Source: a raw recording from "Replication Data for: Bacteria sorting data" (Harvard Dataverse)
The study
Group A Streptococcus is carried by flow through a deterministic lateral displacement (DLD) device, a microfluidic pillar array that sorts particles by effective size. The deposit holds videos and images of bacteria inside device 1 and in batch; this is one of several short array clips.

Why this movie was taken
To record passage along the pillars, probably in the section with the first critical diameter. The authors cropped it to about two pillar rows. Large fixed circles are pillars; small moving objects are inferred to be bacteria or clusters. Flow runs left to right. The species is non-motile, so movement is passive; whether the bacteria were alive is not recorded. Top: transmitted light, probably brightfield, without a fluorescent marker. Bottom: the same frames, lightly smoothed, with static background and pillar vibration subtracted; mid-grey is no change, dark and bright are optical contrast, and faint pillar outlines are artefacts. All frames of the clip are shown, from a JPEG-compressed source enlarged 2x. The file name says 40X; strain, flow rate, scale and frame interval are unknown. No stimulus is recorded.

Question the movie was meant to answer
What path does an object take relative to the pillars, and do its shape and orientation change on the way?

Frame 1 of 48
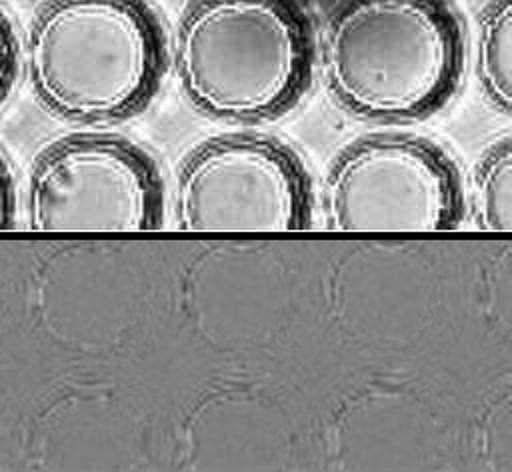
The system is a suspension of Group A Streptococcus, a non-motile, roughly spherical coccus, carried by fluid through an array of round pillars. The cells divide in successive parallel planes, and daughters often stay joined by their shared wall, so the particle the flow carries may be a single coccus, a pair, a chain or a clump. Without flagella, a cell contributes only its size, shape, stiffness and surface to its path. In DLD devices generally, a particle whose effective radius is small stays in its streamline and zigzags between pillar rows, whereas a larger one is bumped by each pillar into the next streamline. A chain complicates this, because its effective size depends on whether it tumbles, aligns with the flow or bends near a pillar. The clip asks which path an object takes and whether its shape and orientation hold.

At this moment no bacterium can be identified in transit. The lane between the two rows is open, and after background subtraction it is almost featureless, with only residual pillar edges. A small dark speck in the lane, just upstream of the third pillar pair, leaves no clear subtracted signal, so it is probably fixed material, perhaps debris or an adhered cell. The empty array serves as the baseline.

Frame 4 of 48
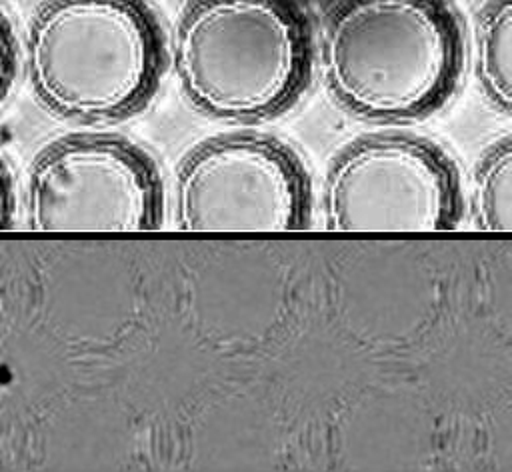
Flow has now delivered the first particle, probably a small clump or short chain of streptococci. It first showed at the upstream edge one frame ago, and more of it has now come in. It is slightly below the lane's midline, toward the lower row, and entering the open space ahead of the first complete pillar pair. With no flagella, the cells are being advected, so the particle's position reflects the streamline it occupied upstream and perhaps its last pillar encounter.

The compact, slightly uneven dark body is probably several cocci held by shared septal walls or sticky surfaces, since one coccus should look smaller and more regular; debris remains possible. Part of it may still be outside the crop, so its length and orientation cannot be judged. One short advance cannot separate zigzag from bump mode. The speck near the third pair has not moved, which supports its being fixed material.

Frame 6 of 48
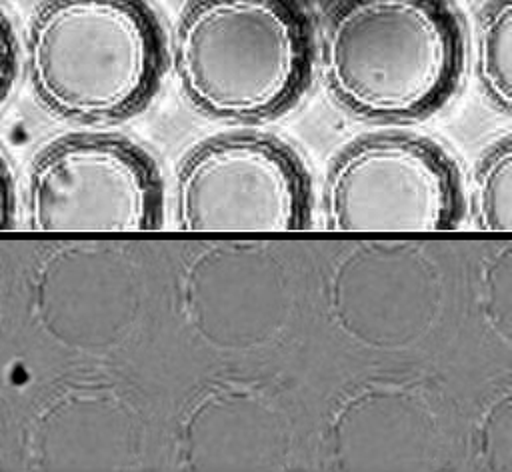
The streptococcal particle is now wholly inside the array and rides the flow through the open space ahead of the first complete pillar pair. It advances in similar small steps with almost no sideways drift, still slightly toward the lower row, as expected for a non-motile body carried along one streamline. It has not yet reached the narrow gap, where the fluid should speed up and the pillar could begin to displace it.

With its whole outline visible, the particle is compact and only slightly longer than wide, with a blunt taper toward the upper row. That makes an extended chain less likely than my earlier note allowed. A small clump of cocci fits better, although a short chain seen end-on or folded would look similar. The outline barely changes between the last two frames, so there is no sign of tumbling or stretching; a near-round body would, however, hide rotation. Zigzag and bump modes remain unresolved.

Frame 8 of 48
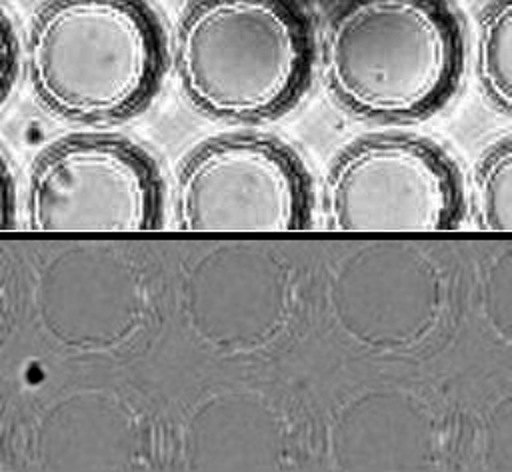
The flow has carried the streptococcal clump to the mouth of the gap between the first complete pillar pair, where the lower pillar's flank begins to curve into its path. It moves downstream in equal steps and hardly shifts sideways, so the fluid is neither clearly accelerating it nor deflecting it yet. Its centre sits only slightly to the lower-row side of the gap's middle, but its lower edge is level with the lower pillar's optical halo, so it will probably have to rise a little to pass, pushed by curving streamlines, by contact with the wall, or both. The halo hides the true wall, so the clearance cannot be judged. This is where the clump's effective radius could start to matter.

The cells hold together as one compact body, with the blunt taper still toward the upper row. Keeping that orientation across these frames argues against fast tumbling, though slow rotation of so round a body could go unnoticed. Shear here has not visibly split or stretched it, consistent with firmly joined cocci. Bump and zigzag remain undecided.

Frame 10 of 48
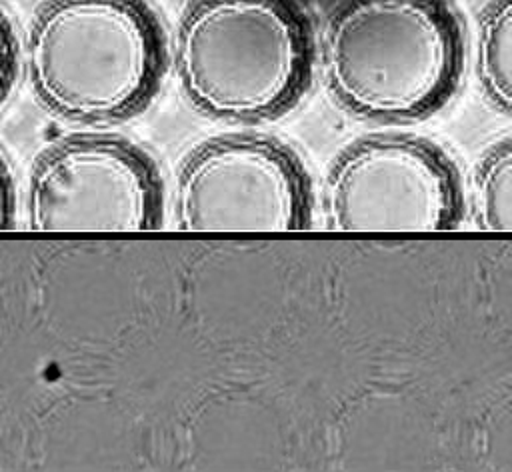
The flow is now pushing the streptococcal clump into the narrowing throat between the first complete pillar pair, and its path has begun to bend. Its steps are starting to lengthen, and it has risen slightly toward the midline as it rounds the upstream shoulder of the lower pillar. This is the rise the gap demands, though it is small. Streamlines converging over the pillar would lift and speed up a passive particle of any size, so it does not yet show that the wall displaced the clump. The gain in speed argues against sticking or strong wall friction.

The clump stays in one piece. Its taper first stands out as a small knob toward the upper row, perhaps a coccus or pair, and then becomes less distinct as the body turns more angular, perhaps tilted downstream. Shear near the pillar could be starting to turn it, but the pillar's optical halo now overlaps its outline, so rotation is only tentative.

Farther downstream the lane is not empty: several very faint bodies have been drifting through the open spaces, closer to the lower row and in shorter steps than the clump's. They are probably single cells, small clusters or debris out of focus, in slower fluid near the lower pillars or near a surface.

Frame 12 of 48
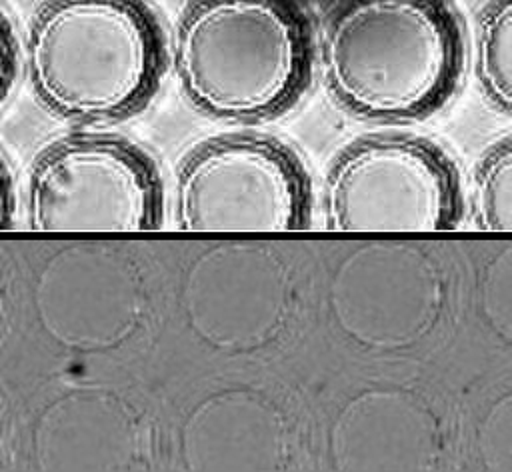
The flow has drawn the streptococcal clump into the throat, just short of the narrowest point between the first complete pillar pair. It has risen a little further over the lower pillar and now rides close to the middle of the gap, with no sign of being held at either wall. Its steps keep lengthening, and the last is about 1.7 times the step in the open space upstream, as expected if the same fluid speeds up through a narrower passage. Near-central passage could come from converging streamlines alone, so a wall bump is still not shown.

The cells remain together as one body, which now looks lower and more drawn out along the flow, with a taper trailing upstream. The clump may be turning into line with the flow or being slightly stretched by its acceleration. However, the pillar halos break up its contrast here, so this needs confirming in open fluid. The side it takes after the gap will bear on bump versus zigzag.

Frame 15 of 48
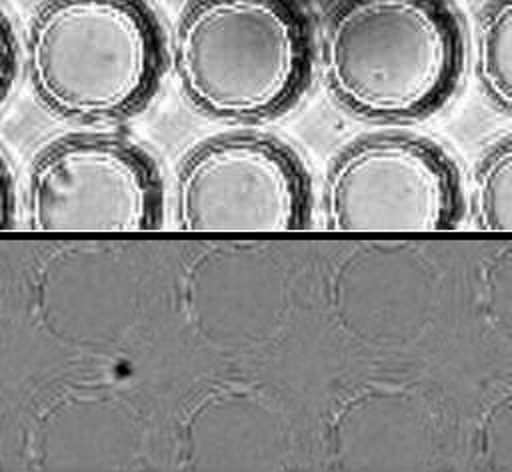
The flow has carried the streptococcal clump through the narrowest part of the first complete gap and out into the start of the widening space beyond. It passes the pillar crests without pausing, takes its longest step just after them, then a shorter one as the gap opens. That longest step is more than twice the step in the open space upstream, a clear effect and what a non-motile body does in fluid that speeds up in a constriction and slows as the passage widens. It stays near mid-gap and sinks only slightly at the end, so there is no visible wall contact, sticking or clear sideways displacement. Bump and zigzag still cannot be told apart.

Now clearer of the pillar halos, the cells form a compact, slightly angular body about as wide as it is long. The drawn-out shape I noted in the throat did not persist, so it was probably brief tilting or halo interference rather than lasting stretch. The clump survived the constriction without visible fragmentation, consistent with firmly joined cocci, though rotation could still be hidden.

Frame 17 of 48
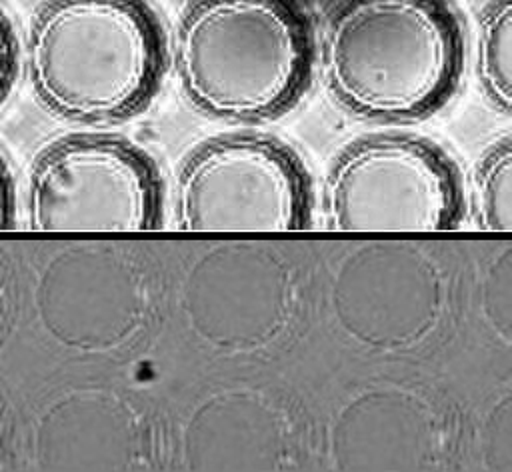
The flow is releasing the streptococcal clump from the throat into the open space behind the first complete pillar pair, where the streamlines spread apart again. It advances in two similar steps, shorter than in the throat, and sinks slightly toward the lower row, partly undoing its earlier rise. A roughly symmetric path past one pillar is expected whether the clump follows its own streamline or is bumped: in arrays whose rows are tilted to the flow, a bumped particle simply keeps its place beside the row [PMC8951003]. The next gaps will be a better test.

In clearer fluid, the clump shows more of its structure: a small knob facing the upper row, set off by a slight waist from a broader base. That is probably one coccus or a pair joined to a few others, which supports a clump over a single cell. The knob lies on the same side as the earlier taper, so the clump may have kept or regained its orientation, although changing focus could also sharpen the waist.

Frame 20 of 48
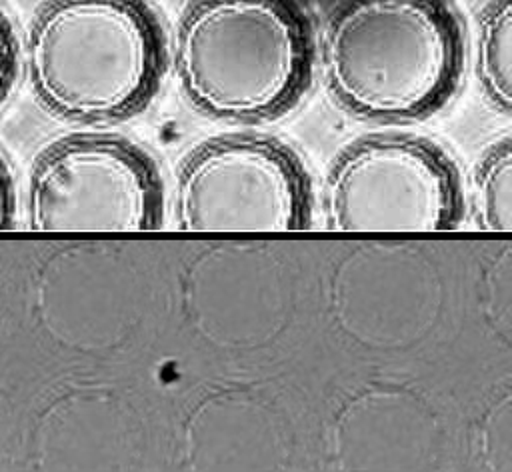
The flow has carried the streptococcal clump to the middle of the open space between the first and second complete pillar pairs, where the wider passage slows the fluid. The clump slows with it: its steps shorten after the first, as expected for cells that only drift with the flow. Its sinking has nearly stopped, leaving it just on the lower-row side of the midline, neither dropping between the lower pillars nor crossing toward the upper row. Bump and zigzag stay open until the next gap.

The clump now probably shows a small rotation. The symmetric waist has given way to a notch on the downstream side that lasts three frames, and the knob leans downstream over its base. Faster fluid nearer the midline would tip the clump this way, although a roll out of the focal plane could look similar. The lasting lobe and notch, with no fragments, fit several firmly joined cocci turning as one fairly rigid body.

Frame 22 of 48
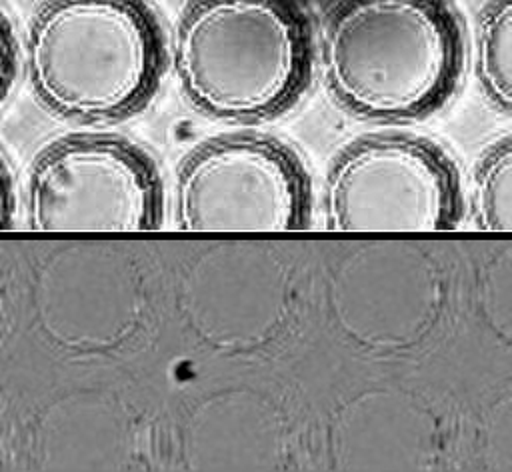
The flow has carried the streptococcal clump past the opening between the lower pillars, and it is now entering the mouth of the second complete gap. It did not drop through that opening, so it stays in this lane for at least one more pillar. This alone does not establish bump mode: in DLD arrays generally, a zigzagging particle also passes several pillars before it switches lanes. The clump advances in two nearly equal steps, so it is no longer clearly slowing. Its sinking has stopped, with at most a slight rise toward the midline, as converging streamlines ahead of the gap would produce.

The cells keep their two-lobed arrangement, with the notch still facing downstream and only small changes in outline. The turn suggested earlier has therefore not clearly continued. Weak shear in this wider space probably leaves the joined cocci drifting almost without rotation, though a slow roll out of the focal plane would be hard to see.

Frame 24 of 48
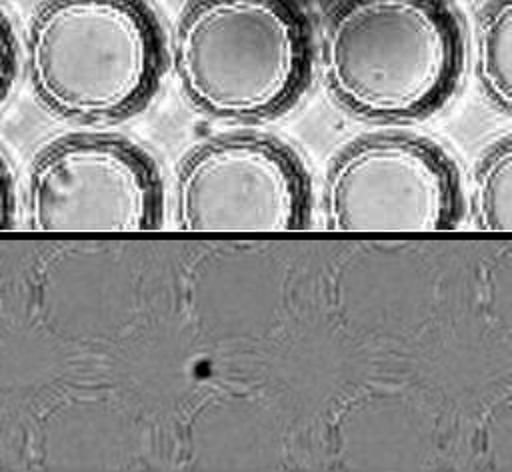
The flow is drawing the streptococcal clump into the narrowing entrance of the second complete gap, and its path has begun to bend over the lower pillar's upstream shoulder, much as at the first. Its steps are lengthening again, and it rises slightly, almost to the midline. Converging streamlines would lift and speed it up this way without wall contact. The gain in speed gives no sign of sticking, and the clump approaches this pillar at nearly the same height as the first, so it has kept its place beside the row. Bump and zigzag remain unresolved.

The downstream notch shrinks and is almost gone, leaving a rounder, more compact body. The joined cocci may be rolling so that one lobe hides the other, or a flexible clump may be folding closer under the changing shear. Pillar halos are also starting to overlap the outline, so neither is established. No fragment separates, so the cells remain together.

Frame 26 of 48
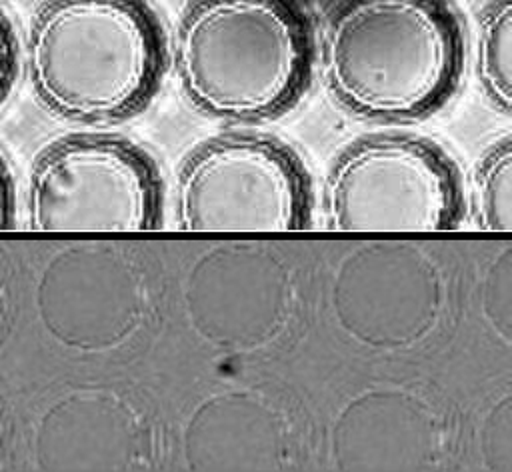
The flow has drawn the streptococcal clump deep into the second complete gap, just short of its narrowest point. Its second step is longer than its first, as expected for passive cells in fluid that speeds up through a constriction. The clump rises only a little more and now rides near mid-gap, with no pause or visible wall contact. It rode through the first gap at nearly the same height, so no shift relative to the pillar row is building up. That alone does not mean it stayed on one streamline: if the row is tilted to the flow, streamlines shift against it from pillar to pillar, and holding place beside the row is what a bumped particle does [PMC8951003]. Whether it later drops between lower pillars still has to separate bump from zigzag.

The body loses contrast and looks smaller, flatter and more wedge-shaped, much as it did in the first throat. Because that change reversed in open fluid, overlap with the pillar halos is the likelier cause, although the joined cocci could be tilting into the flow at each constriction. No fragment separates.

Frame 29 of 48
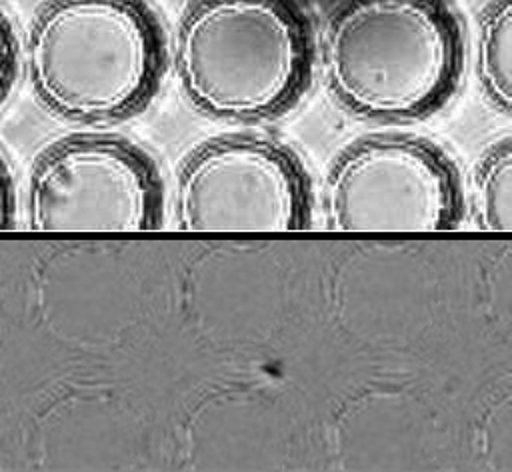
The flow has carried the streptococcal clump past the narrowest part of the second complete gap and is starting to release it into the widening space beyond. It passes the pillar crests without pausing, in two nearly equal long steps, then takes a shorter one, as expected for non-motile cells in fluid that slows when the passage opens. The clump is highest near the crests and then sinks slightly toward the lower row, repeating its path through the first gap. Holding the same place beside the row for a second pillar is compatible with bump mode, but also with the stretch of a zigzag path between two drops, and no drop between lower pillars has occurred.

The body now looks slanted, its denser part pointing downstream and toward the lower row, with a fainter lobe on its upper downstream side. The joined cocci may be regaining their two-lobed outline in a rotated position, but halos still distort the edges. No fragment separates, so the clump holds together through this second constriction.

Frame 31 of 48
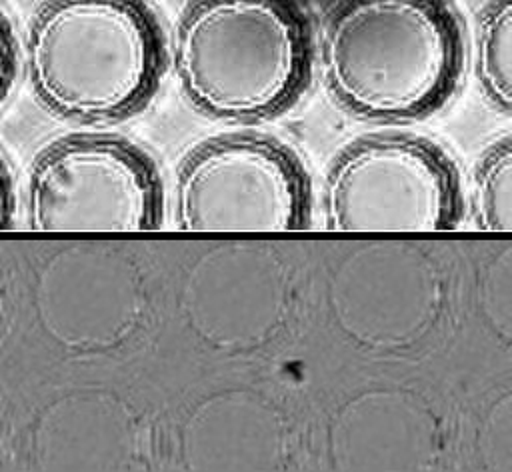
The flow has released the streptococcal clump from the second complete gap into the open space beyond, toward the opening between the second and third lower pillars. It advances in two nearly equal steps, shorter than in the throat, and holds almost level, close to the midline. The slight sinking seen on leaving the throat has therefore paused, and nothing yet suggests a drop between the lower pillars. Bump and zigzag remain open.

Away from the pillar halos, the clump first looks compact, then shows a notch facing downstream between an upper and a lower lobe, with a blunt point trailing upstream. The notch resembles the one in the previous open space, so the joined cocci have probably kept their arrangement through the constriction, and its loss in the throat was partly optical. The lobes look more splayed now, so a small rotation or roll is possible. No fragment separates.

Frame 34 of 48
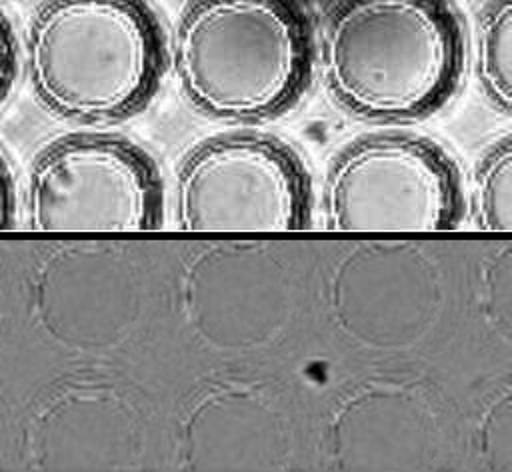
The flow has carried the streptococcal clump to the middle of the opening between the second and third lower pillars, the place where a zigzagging particle could drop into the neighbouring lane. It does not drop: three nearly equal, fairly short steps take it downstream with only a slight sinking, which leaves it a little to the lower-row side of the midline, as in the previous open space. The fluid here is probably slow and nearly uniform, so the non-motile cells simply keep pace with it. The clump has now kept its place beside the row across two pillars, which suits bump mode but could still be part of a zigzag.

The notch facing downstream becomes shallower, leaving a compact, roughly triangular body with its blunt point still trailing upstream. The lasting orientation argues against tumbling. The joined cocci may be rolling slightly out of the focal plane, or folding a little closer; a small focus change would look similar. No fragment separates. The fixed speck just ahead has not moved, and the clump has not yet reached it.

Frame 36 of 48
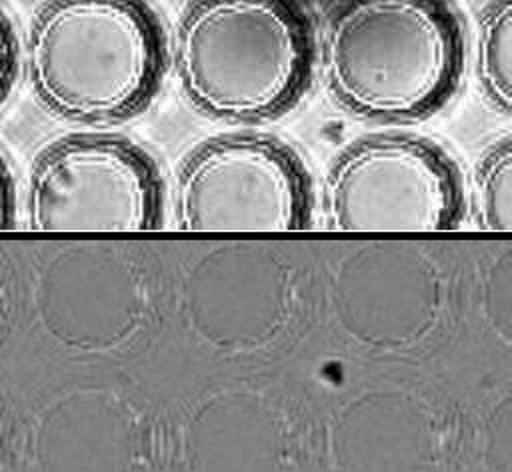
The flow has carried the streptococcal clump past the middle of the opening between the second and third lower pillars and to the mouth of the third gap, again without a drop into the neighbouring lane. It takes two nearly equal steps at constant height, so converging streamlines have not yet visibly lifted it. The clump now overlaps the fixed speck but neither pauses nor swerves. The speck is therefore probably at another depth, perhaps on the floor or ceiling, although the encounter is not finished.

The joined cocci remain a compact triangle with the blunt point upstream, and their downstream notch has almost closed. It also shrank on approaching the second gap, so the changing shear may roll or fold the clump here, though pillar halos could contribute.

Farther ahead, near the next lower pillar, a very faint smudge drifts downstream more slowly than the clump. It may be another particle out of focus in slower fluid near a surface, but this is tentative.

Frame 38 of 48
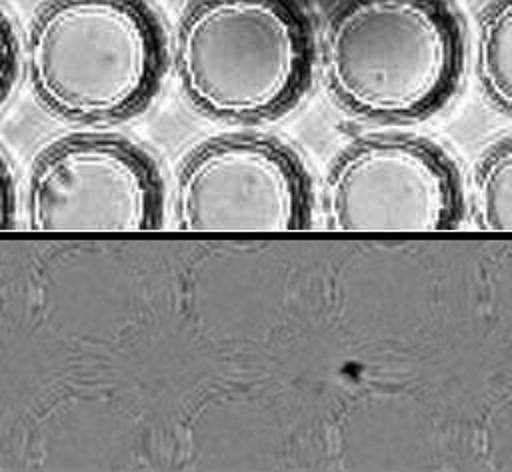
The flow is drawing the streptococcal clump into the narrowing entrance of the third complete gap, and its path again lifts slightly over the lower pillar's upstream shoulder. Its second step is a little longer than its first, as expected for passive cells where converging fluid begins to speed up. The repeated small rise shows the clump keeping its place beside the row; bump and zigzag remain unresolved.

The clump crosses the fixed speck's place without pausing or swerving, which supports their lying at different depths. The speck cannot yet be told apart from the clump and pillar halos.

The compact triangle becomes more angular: its upper lobe reaches downstream, with a smaller projection toward the lower pillar. The joined cocci may be tipping forward in stronger shear, but halos now overlap the edges. No fragment separates.

The smudge ahead keeps drifting at roughly two-thirds of the clump's pace, closer to the lower row, and fades near the end of the field. That fits a body in slower fluid, next to the lower pillars or near a surface.

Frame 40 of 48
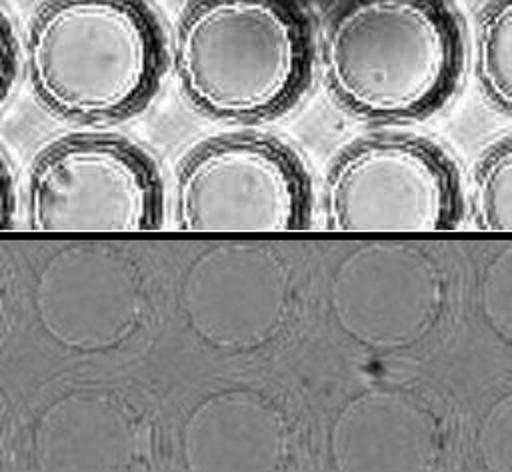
The flow has drawn the streptococcal clump deep into the third complete gap, just short of its narrowest point. Its second step is longer than its first, as expected for non-motile cells in fluid speeding up through a constriction. The clump rises slightly again and now rides near mid-gap without pausing. This third similar approach shows it still holding its place beside the row, but its exit must be seen before bump or zigzag is favoured.

The fixed speck is visible again in its original place, now behind the clump. The passing cells neither dislodged it nor stuck to it, which strengthens the case that it is attached at another depth.

The clump loses contrast and looks smaller, with a faint point trailing upstream. Similar fading reversed after both earlier gaps, so halo overlap is likelier than cell loss, although tilting remains possible. No fragment is seen separating. Two very faint spots behind it, closer to the lower row, creep downstream more slowly; they were already present before the clump entered this throat, so they are not pieces of it. They could be out-of-focus cells in slower fluid near a surface or near the lower pillars.

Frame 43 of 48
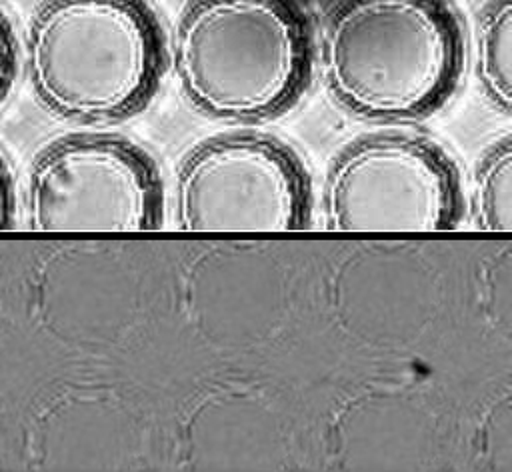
The flow has carried the streptococcal clump through the narrowest part of the third complete gap and is starting to release it into the widening space beyond. The cells pass the crests in two nearly equal long steps, then take a shorter one, the same rhythm as at the second gap and what drifting cells would do as the fluid slows again. The clump stays near mid-gap, with at most a trace of sinking and no pause or visible wall contact. Three similar passages show that no shift relative to the row is accumulating, which is compatible with bump mode, but bump and zigzag remain unresolved.

The clump regains contrast on leaving the halos, so the earlier fading was probably optical rather than cell loss. It emerges as a slanted wedge pointing downstream and toward the lower row, much as after the second gap, suggesting that the joined cocci keep their arrangement; no fragment is seen.

One faint spot behind it creeps downstream while the other fades. The clump itself crossed that same stretch about one and a half times as fast, so the wider passage does not explain the difference. The spots ride nearer the lower row, where fluid is slower, or lie near a surface.

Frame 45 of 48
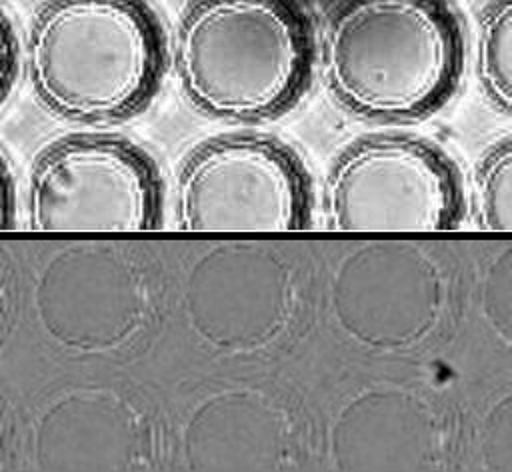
The flow is releasing the streptococcal clump from the third complete gap into the widening space behind it. The cells advance in two similar steps, shorter than in the throat, and sink slightly toward the lower row, mostly in the first. This again undoes the small rise over the lower pillar, as diverging streamlines would do to a passive body. A third nearly symmetric passage leaves the clump at the same place beside the row. It is only now approaching the next opening between lower pillars, so a drop there, and with it the choice between zigzag and bump, is still undecided.

As the halos recede, the slanted wedge becomes an arrowhead: an upper lobe and a broader base meet in a point facing downstream, with a shallow notch on the upstream side. In the earlier open spaces the notch faced downstream, so the joined cocci have probably turned or rolled, weakening my suggestion that their orientation repeats after each gap. A bright fringe on the upstream side could exaggerate the notch. No fragment separates.

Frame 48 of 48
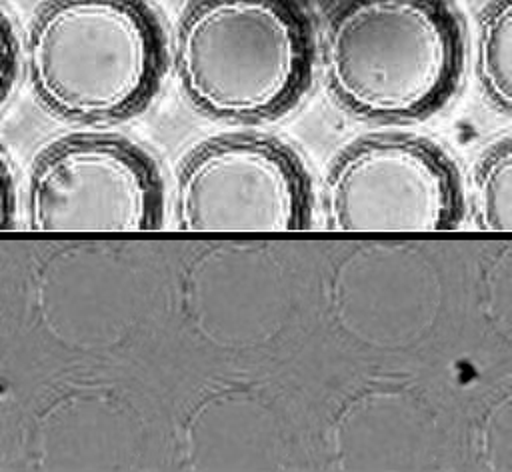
The clip ends with the streptococcal clump drifting through the middle of the third opening between lower pillars, still in the same lane. Its short, similar steps fit passive cells in slower, wider fluid, and its sinking has stopped, so no drop occurs here either.

The clump sits as far below the midline here as in the earlier open spaces, to within about one hundredth of the pillar spacing, so it has followed the row across three pillars. If the row is tilted to the mean flow, as is usual in DLD, a particle above the critical size is held beside its row in this way, whereas a smaller one follows the shifting streamlines and eventually crosses [PMC8951003]. Bump-like travel is plausible, but the tilt to the flow is unknown and three gaps are too few.

The upstream notch deepens between two lobes and persists, while the point still faces downstream. The joined cocci thus ended in a different orientation, probably by slow rolling, without visible fragmentation.

A second dark particle is just entering upstream, closer to the lower row, so it may take another path.

